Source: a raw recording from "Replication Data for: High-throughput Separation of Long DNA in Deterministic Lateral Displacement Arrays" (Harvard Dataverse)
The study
The authors drive purified, stained DNA by pressure through PDMS micropillar arrays (deterministic lateral displacement). By design, objects above a threshold size are shifted sideways, while smaller ones follow the flow. They vary DNA length, concentration, pressure and device. There are no cells or enzymes; the motion is passive.

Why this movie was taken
It is one of a series recording where DNA leaves the array at different pressures and concentrations. Here phage T4 DNA (166 kbp), 23 µg/mL in 0.26x TE, runs with water plus Pluronic as running buffer, at 10 mbar (mean speed in the gaps about 53 µm/s), 22 °C. The sample was fed in along one side, beside DNA-free buffer. The view is the outlet region; flow is inferred to run bottom to top. Grey is widefield fluorescence of YOYO-stained DNA; pillars are unstained (pitch about 18 µm, gaps 2.8 µm, row shift 1/50). 10x, 1.6 µm/pixel, about 819 µm across. 220 consecutive frames, 101.7 ms apart, 100 ms exposure, 18.82 to 41.10 s of a 60 s recording. Flow start is unknown; contrast is fixed (gamma 0.7, light smoothing). Brightness cannot be compared between movies.

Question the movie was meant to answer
Where across the array does the DNA leave at this pressure and concentration, and does the stream change over time?

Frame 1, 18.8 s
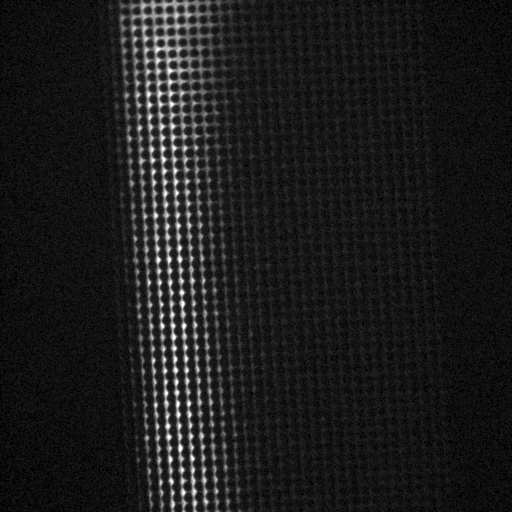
Stained T4 DNA molecules, long flexible coils, are being carried by pressure-driven flow through a forest of unstained pillars. At each row, a coil that behaves as larger than the critical size should be bumped sideways along the tilted lanes, while one that behaves as smaller follows the water. DNA has no fixed size here: shear can stretch or compress it, and at 23 µg/mL neighbouring T4 coils probably overlap, by my rough estimate, so the solution may act collectively and elastically. The recording asks where this DNA leaves and whether that holds over time.

At this moment the DNA forms one stream about 160–170 µm wide against one side of the array, and the rest carries little signal. This frame alone cannot say whether displacement put it there, since the feed side is not given. Upstream (inferred), the molecules keep mainly to the lanes between pillar columns. Downstream, they also fill the spaces between successive pillars, and the stream's inner edge becomes more diffuse. DNA may be entering slow-moving pockets and crossing lanes there, possibly through collective effects, but a change in local flow or focus could contribute. Single molecules are not resolved, so brightness reports local DNA amount.

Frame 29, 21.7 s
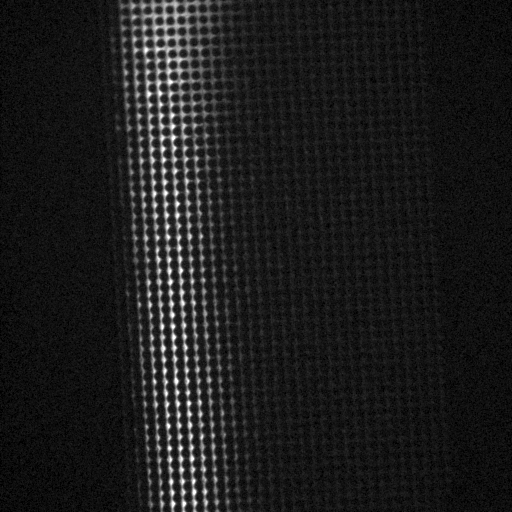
The T4 DNA stream holds its place while its contents move: DNA-rich and DNA-poor parcels slide along the lanes from one pillar row to the next, always toward the outlet. In the richest lanes they travel at about 35 µm/s, so DNA advances roughly 100 µm, nearly six rows, in these 2.9 s. In the outermost DNA-rich lane one parcel, about 40% above that lane's average, covers about that distance. This motion supports the inferred flow direction directly. The stream keeps the same side and width, and the rest of the array remains nearly empty.

The DNA filling the spaces between successive pillars stays in the downstream region instead of sliding along with these parcels. That argues against a passing clump and favours a condition tied to position, such as slower or altered local flow near the outlet. The parcels there move at only about 26 µm/s, so the DNA does slow where the spaces fill.

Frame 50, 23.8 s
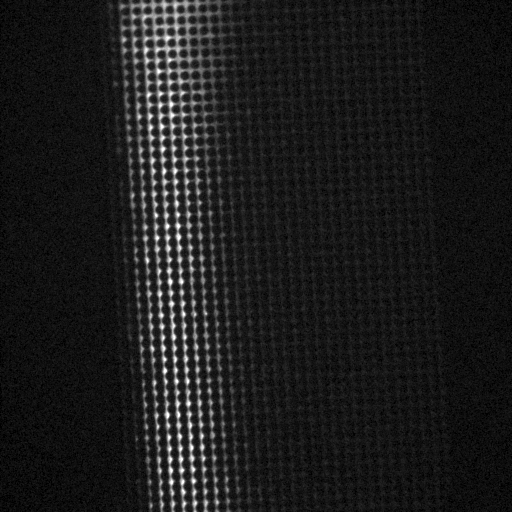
The T4 DNA stream is in a steady state overall: parcels richer and poorer in DNA keep passing through, but they leave along the same side, with the same width and the same gradual fall-off across the inner lanes. In the richest lanes they advance at about 34 µm/s, some 70 µm or four rows in this interval. Near the outlet, in the outermost DNA-rich lane, one parcel rises to nearly half above that lane's average as it leaves. The parcels move lane by lane, with little coordination between neighbours.

The DNA filling the spaces between pillars stays in the downstream part, where parcels in the lanes move at only about 25 µm/s. Its steady position while DNA streams past strengthens the case for a position-bound cause. Upstream, the lanes keep a fixed beaded pattern repeating at the pillar pitch. The beads are probably sites where the lane widens between gaps and holds more DNA; the parcels show as beads brightening in turn along a lane.

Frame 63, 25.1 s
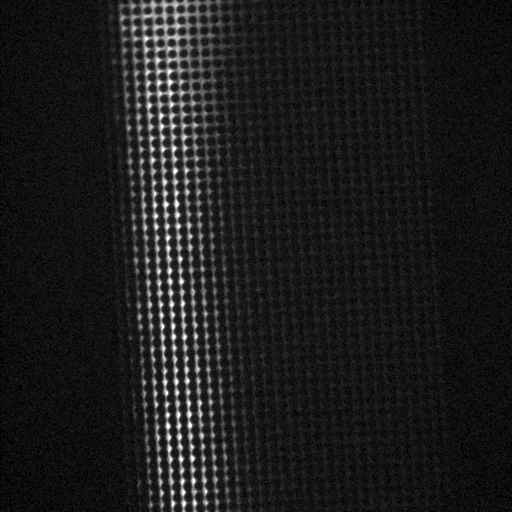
The T4 DNA stream keeps the same side and width, and the extra DNA between pillars stays in the downstream rows, while parcels of uneven DNA content go on moving through the lanes. In 1.3 s those in the richest lanes advance about 45 µm, between two and three rows. In the outermost DNA-rich lane a parcel almost half richer than that lane's average moves downstream through mid-view, while a stretch about a third poorer follows the next lane.

Individual beads therefore brighten and dim in order, each slightly after its upstream neighbour. At 23 µg/mL there is roughly one T4 molecule per 8 µm³, so each bead probably averages many overlapping coils, if the DNA here is near its feed concentration. Variations of about 10% in the core lanes and more at the outer edge therefore suggest uneven supply or bunching of many coils, rather than single molecules passing. Rearrangements or stretching within a parcel remain hidden.

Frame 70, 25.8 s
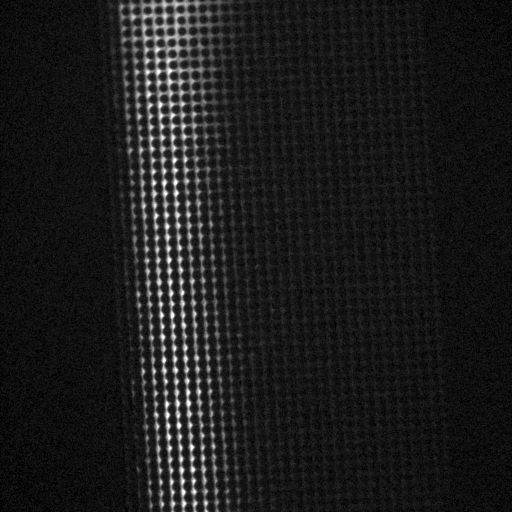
Over these 0.7 s the T4 DNA parcels advance about 25 µm in the richest lanes, under one and a half pillar rows, and the stream itself does not shift. The same DNA-rich parcel in the outermost rich lane moves on, with a DNA-poor stretch well ahead of it in the same lane. Outlet side, width and the extra DNA between downstream pillars all hold, so there is no rapid instability of the stream as a whole.

The steady inner gradient is unlikely to come from diffusion within this field. A free T4 coil diffuses at probably a few tenths of a µm² per second, so even in the roughly 24 s needed to cross the view at the parcels' speeds it would wander only about 3–4 µm sideways, well short of the 18 µm pitch; overlap with neighbours would probably slow it further. The gradient was therefore probably set largely upstream, or by flow carrying DNA between lanes, though out-of-focus light could soften it.

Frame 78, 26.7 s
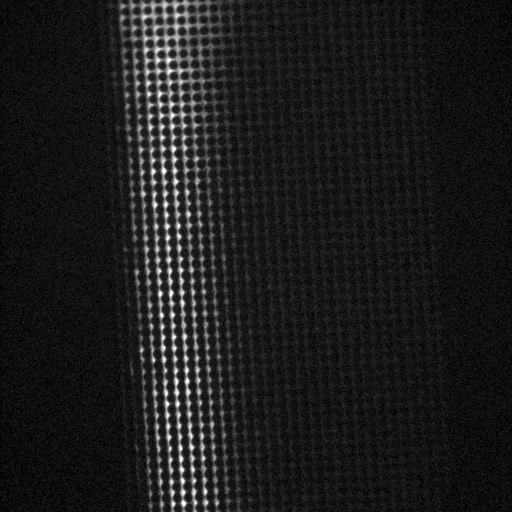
The T4 DNA stream stays in place while its parcels advance about 28 µm in 0.8 s, between one and two pillar rows. Another DNA-rich parcel, about 60% above the average of the outermost rich lane, now follows the earlier one through the middle of the view, with a DNA-poor stretch between them. Lanes inside the stream move at about 34 µm/s, whereas DNA in the thin inner fringe moves at about 41 µm/s, so the crowded solution probably flows more slowly than its dilute edge.

Steady lanes need not mean relaxed molecules. At the parcels' speed a coil meets a new constriction about every half second, whereas a free T4 coil probably needs around a second or more to relax after stretching, and longer when crowded. The DNA therefore probably carries some deformation from one gap to the next. Such elastic memory drives device-scale waves in more concentrated DNA at high flow velocity, and these can disturb this kind of sorting [PMC10893274]. Here the parcels run independently from lane to lane, so no such coordinated wave is visible.

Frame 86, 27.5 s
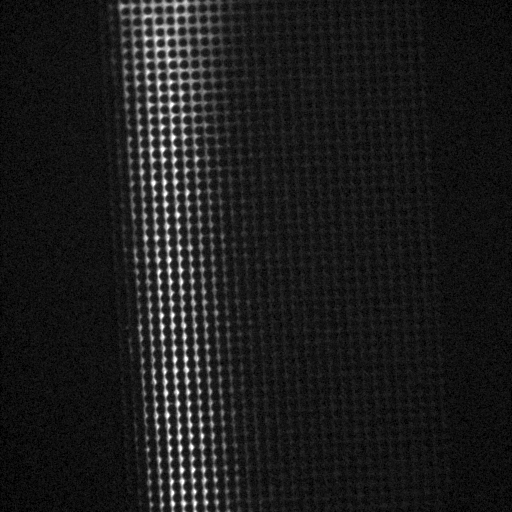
The T4 DNA parcels keep moving downstream within their lanes, about 28 µm in this interval or between one and two pillar rows, while the stream leaves along the same side. The rich parcel in the outermost DNA-rich lane is still two-thirds above average and holds together as it goes, and an earlier one leaves at the outlet end. The DNA between pillars stays in the downstream rows, where the flow of parcels is slower.

The DNA's lane-keeping has to be read cautiously. With a row shift of 1/50, a coil displaced at every pillar stays in its tilted lane, whereas one behaving as small should slip by only about one lane per 50 rows. This view holds roughly 45 rows, so the two behaviours would separate here by less than one 18 µm pitch, less than the soft inner edge could reveal clearly. The stream's path in this view therefore cannot show whether the DNA is being displaced; any displacement would have accumulated mostly upstream, and judging it requires the inlet position.

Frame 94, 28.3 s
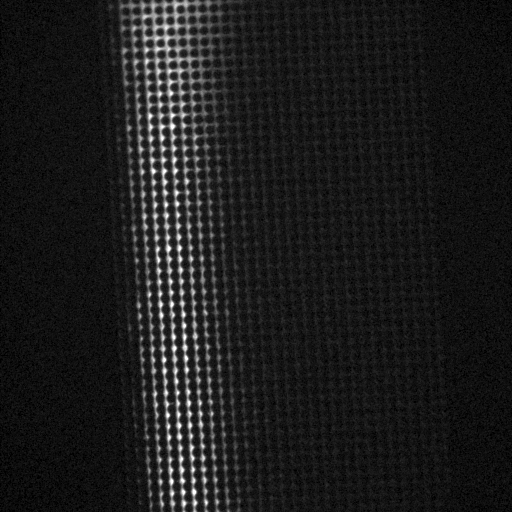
The T4 DNA stream keeps its lanes and outlet side while the parcels inside it advance about 28 µm in 0.8 s, between one and two pillar rows. The rich parcel in the outermost DNA-rich lane is still about half above average and still moving downstream. DNA fills the spaces between pillars only in the downstream rows.

The rest of the array is not completely dark. Its faint signal falls steeply over the first lanes beyond the stream, then flattens, and declines slowly toward the far wall. Over roughly the nearer half of that region, weak brightenings also move downstream at about 45–50 µm/s, so a little DNA really does travel there, faster than in the crowded stream. That fits a thin inner fringe of DNA shed from the stream, or fed in upstream. Toward the far wall no such motion can be detected, and weakly fluorescent free YOYO, traces of DNA or general background light could supply what remains.

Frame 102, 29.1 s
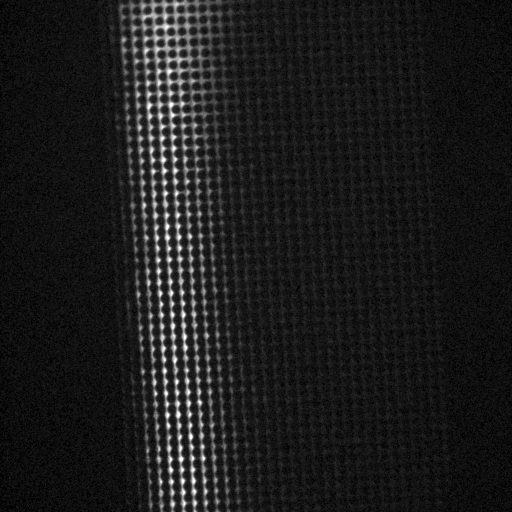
The T4 DNA stream does not shift while its parcels advance about 28 µm in 0.8 s, between one and two pillar rows. The rich parcel in the outermost DNA-rich lane continues downstream, and the DNA between the downstream pillars stays as it was.

The stream is not packed tightly against the side wall. The edge strip and the first full lane beside the wall carry little DNA, and the most DNA-rich lanes lie several pitches inward. The lanes run parallel to the array's edge through most of the view, but that edge is stepped: near the upstream end it moves in by one pitch, so one lane ends at this wall and another begins at the far side. The tilted lanes thus lead into the wall beside the stream, which is where displacement should push DNA, and that fits the side it occupies. A DNA-poor margin might mean that displacement is incomplete, or that wall flow or crowding holds the coils off. The one-pitch step cannot settle which, and the inlet position is still needed.

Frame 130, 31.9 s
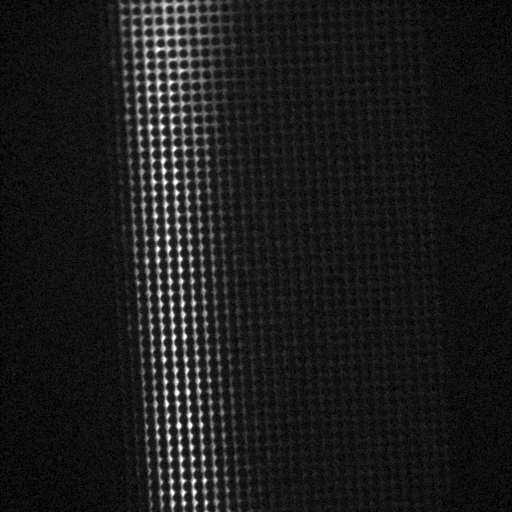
The T4 DNA stream keeps the same lanes, outlet side and soft inner edge over 2.8 s, while its parcels advance about 100 µm, between five and six pillar rows. DNA-rich and DNA-poor parcels, about 30% above and 25% below their lane averages, can be followed along the outer lanes through the whole interval. In the downstream rows the richest lanes carry them at only about 24 µm/s.

DNA fills the spaces between successive pillars only downstream, and on the inner side of the stream this zone reaches several rows further upstream, so its border is oblique. Outside the stream, the faint signal forms a grid with cross-links between lanes even beside the upstream rows. Those spaces can therefore be resolved there, and their darkness within the stream probably reflects real exclusion of DNA from the slow pockets. This weakens a pure focus explanation, though a tilted focal plane could still contribute to the oblique border.

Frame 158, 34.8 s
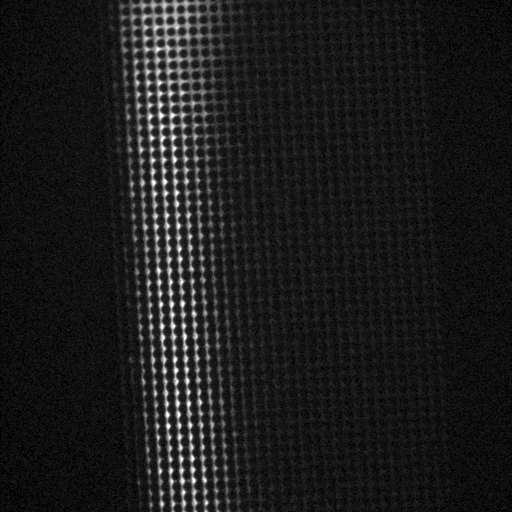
The T4 DNA stream keeps its lanes and outlet side while parcels advance about 100 µm in 2.8 s. In a few downstream rows DNA seems to reach slightly further inward. This fits a DNA-rich band passing along one of the inner lanes, where beads stand about 20% above average before it moves on, rather than a lasting widening. The lanes on either side of it gain little.

In the richest lanes the DNA needs about half a second per row, and nearer two-thirds of a second in the last rows before the outlet. The 16 s so far would thus carry stream DNA roughly 550–600 µm, about two-thirds of the view, and a full crossing would take about 24 s. Most of the DNA seen at the start has probably left, but a complete exchange has not yet been tested. The steadiness of the stream still points to a constant supply, since every row has received new parcels many times.

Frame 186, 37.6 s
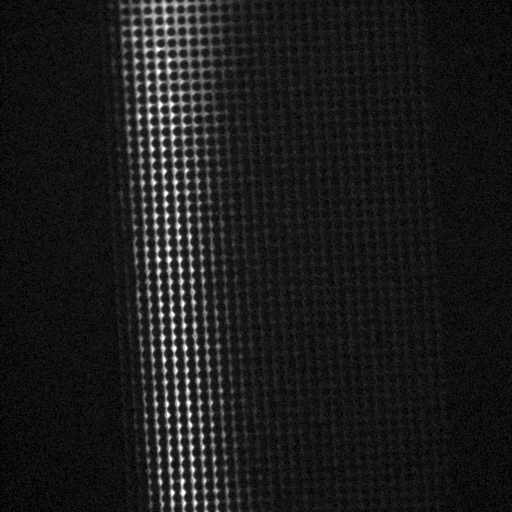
The T4 DNA stream follows the same lanes toward the same side over these 2.8 s, while its parcels move on at about 35 µm/s; a DNA-rich one in an inner lane advances faster, by more than 100 µm. The downstream zone with DNA between pillars keeps its oblique upstream border. Over 18.8 s the stream's mean position has shifted by no more than about 2 µm, so any oscillation is far smaller than one lane.

Downstream, each pillar row holds a third to a half more DNA signal than the rows upstream, even allowing for the smaller rise in the faint area beside the stream. The gain is lopsided: the inner lanes fill and the mean position moves about 10 µm inward, while the outer edge stays sharp. Defocus alone should spread light evenly without adding any. Meanwhile the DNA slows from about 37 to 25–28 µm/s, enough to balance the extra storage, so about the same amount passes each row. The DNA is therefore probably slowing and backing up into the pockets; why the flow changes there remains open.

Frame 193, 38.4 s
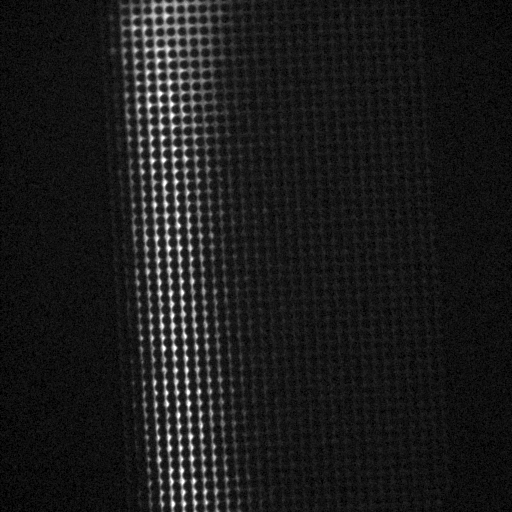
The T4 DNA stream keeps the same lanes and outlet side over 0.7 s, while parcels in the richest lanes advance about 24 µm, just over one pillar row. A DNA-poor stretch, more than a third below average, passes along one of the richer lanes near the upstream end. DNA still fills the spaces between pillars only in the downstream rows.

The average beads stay locked to the pillar lattice while DNA moves through them. This is not a stroboscopic illusion: the parcels move only about 3.5–4 µm per frame, and a train of clumps would need roughly 180 µm/s to advance one full 18 µm pitch each frame and so look still. The beads therefore probably mark places where the lane geometry holds more DNA, and the moving part is the rise and fall of their brightness. Each 100 ms exposure blurs motion over those few µm, so weak, short-lived fluctuations smaller than a bead could go unseen.

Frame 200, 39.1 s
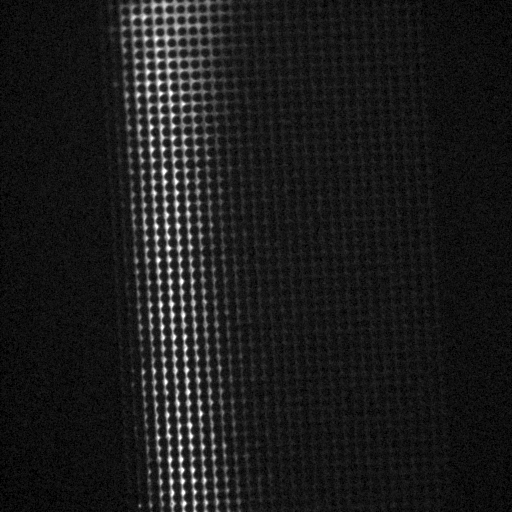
The T4 DNA stream does not shift, and parcels in its richest lanes advance about 24 µm in 0.7 s, just over one pillar row. A DNA-poor stretch, now about 40% below average, moves on along one of them. DNA fills the spaces between pillars only in the downstream rows.

The DNA-poor lane beside the stream's outer edge contains isolated specks that move downstream along that lane at about 40 µm/s, slightly faster than the parcels in the crowded lanes. These could be single T4 coils or small clusters, sparse enough there to stand apart, whereas the crowded lanes blend many molecules into beads. An especially bright one has just entered at the upstream end. They show that the margin is not closed to DNA and that a few molecules travel outside the main stream.

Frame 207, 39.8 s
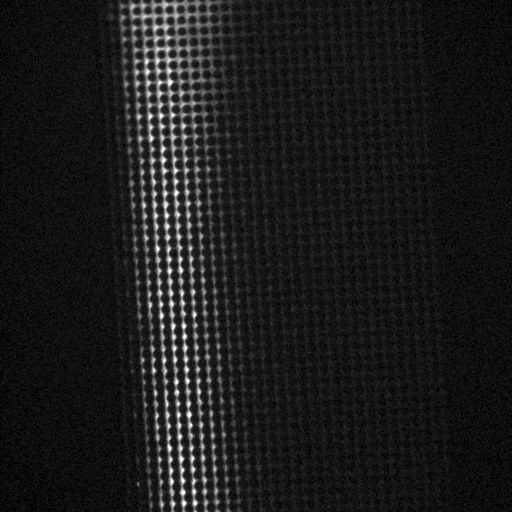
The bright speck that entered the DNA-poor margin, probably a single T4 coil or small cluster, moves downstream with the flow. It advances about 34 µm in 0.7 s, nearly two pillar rows, while keeping to its tilted lane. That is about 47 µm/s, somewhat below the stated mean gap speed of 53 µm/s, as expected if it slows in the wider spaces between gaps.

At about 0.4 s per row, it travels faster than the DNA-rich parcels of the main stream, which move at about 34 µm/s here and need about half a second. Overlapping coils raise viscosity, which could explain the slower crowded lanes. In the outermost rich lane, a stretch with almost half the usual DNA missing passes mid-view. The main stream's lanes, outlet side and downstream filling all persist.

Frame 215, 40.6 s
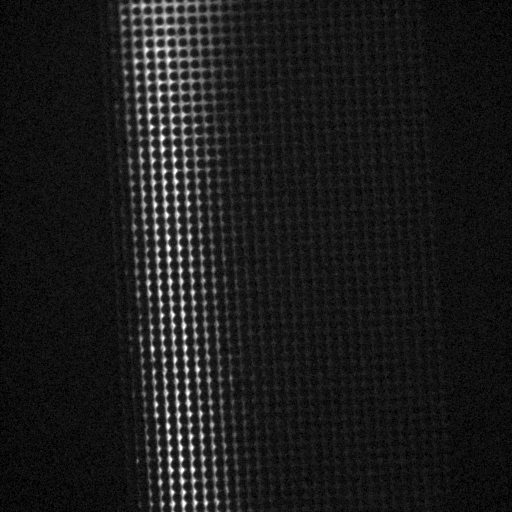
The isolated DNA object in the margin beside the wall keeps moving downstream in the same tilted lane. It covers about 37 µm in 0.8 s, roughly two pillar rows. That is about 45 µm/s, essentially the same as before.

The object also stays compact. A fully stretched T4 molecule would be over 50 µm long, about three pitches, whereas this one spans only about 6 µm along the lane, much of it probably motion blur. If it is a single coil, it is therefore far from fully extended, though modest stretching would be hidden. Molecules in the crowded stream could behave differently.

The main stream did not shift: over nearly 22 s its outlet side, width and downstream filling have all held, while DNA-rich and DNA-poor parcels continue to pass along its lanes.

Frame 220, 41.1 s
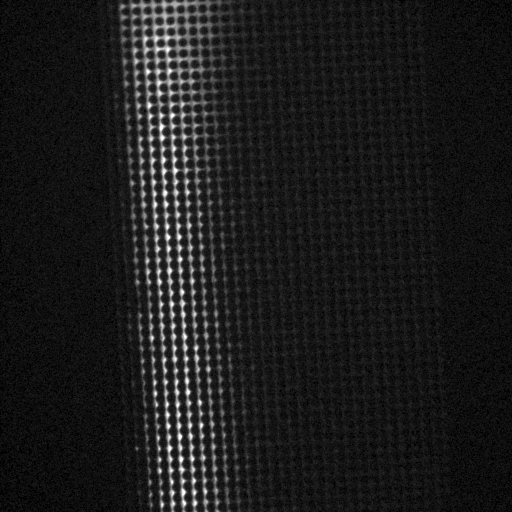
The lone DNA object in the sparse margin, probably a single T4 coil or small cluster, moves in steps. It lingers for about 0.3 s, then appears roughly one pillar row (18 µm) further downstream and lingers again. A fainter one behind it does the same. That fits flow that slows in the wider spaces and speeds through the narrow gaps, although brief contact with a pillar is possible. The brighter object has kept this up row after row since it entered two seconds ago, averaging about 45 µm/s, which would carry it across the view in 18–20 s. Similar lingering could help make the stream's beads bright.

The main stream did not shift. Over 22 s the DNA left along the same side with constant width and a soft inner edge, while uneven parcels travelled independently down its lanes; no coordinated wave or drift developed at this pressure and concentration. Whether displacement put it there still depends on the inlet position, and why the DNA slows and fills the downstream spaces remains unexplained.

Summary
Pressure carries long, flexible T4 DNA coils through narrow gaps between pillars. Coils that behave as larger than the critical size should be pushed sideways along tilted lanes, while shear and crowding can change their effective size. From 18.8 to 41.1 s, the DNA stayed in one stream about 160–170 µm wide, near one side wall and roughly a third of the array's width. Its lanes held steady bead-like maxima locked to the pillar lattice, but DNA-rich and DNA-poor parcels moved through them throughout, directly confirming the inferred flow direction. They travelled at about 35–39 µm/s in the richest lanes, slowing to about 25–28 µm/s near the outlet. Isolated objects in the margin and DNA in the inner fringe moved faster, at about 40–50 µm/s. Upstream, DNA kept mainly to the lanes. Downstream, it also filled the spaces between successive pillars. The parcels ran nearly independently from lane to lane, so no coordinated wave appeared. Individual coils in the main stream could not be resolved, so their stretching remains unknown.

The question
The movie answers the question clearly for this view and these 22 s. DNA leaves near one side, with its richest lanes roughly 70–115 µm from that wall and a soft inner edge. The stream's mean position changed by no more than about 2 µm. Crossing the view takes about 24 s in the richest lanes, so the record spans slightly less than one full exchange, and slower drift cannot be excluded. It only partly explains the position: the inlet side is not given, and displaced and undisplaced coils would separate by less than one pitch here. In the same series, the 100 mbar recording shows the main stream on this side too, but at 1000 mbar it lies past mid-array, about 300 µm from this wall. If the feed was the same, that suggests the DNA is displaced toward this wall at 10 mbar and less so at 1000 mbar.

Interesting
First, DNA fills the spaces between pillars only downstream, behind an oblique border. Each row there holds a third to a half more signal, the gain is on the inner side, and the DNA slows about enough to balance it. Defocus alone is therefore unlikely. Similar extra filling near the outlet at 100 and 1000 mbar points to altered flow tied to position. The pattern is firm, its cause uncertain; tracer beads without DNA and a view further downstream would test it.

Second, the crowded stream carries parcels differing by tens of percent from their lane's average and moves more slowly than its dilute edges. Uneven supply, bunching or higher viscosity could explain this. The motion is certain, the cause is not. Comparing dilutions at one pressure, with sparsely labelled coils among unlabelled DNA, would separate these.

Third, the lanes beside the wall stay DNA-poor, and lone objects there advance in steps, lingering once per pillar row. Flow slowing between gaps, or brief pillar contact, could explain the steps; incomplete displacement, wall flow or crowding could explain the margin. Confidence in the stepping is moderate, from few objects. Faster, higher-magnification imaging from inlet to outlet, with rigid beads as controls, would help.

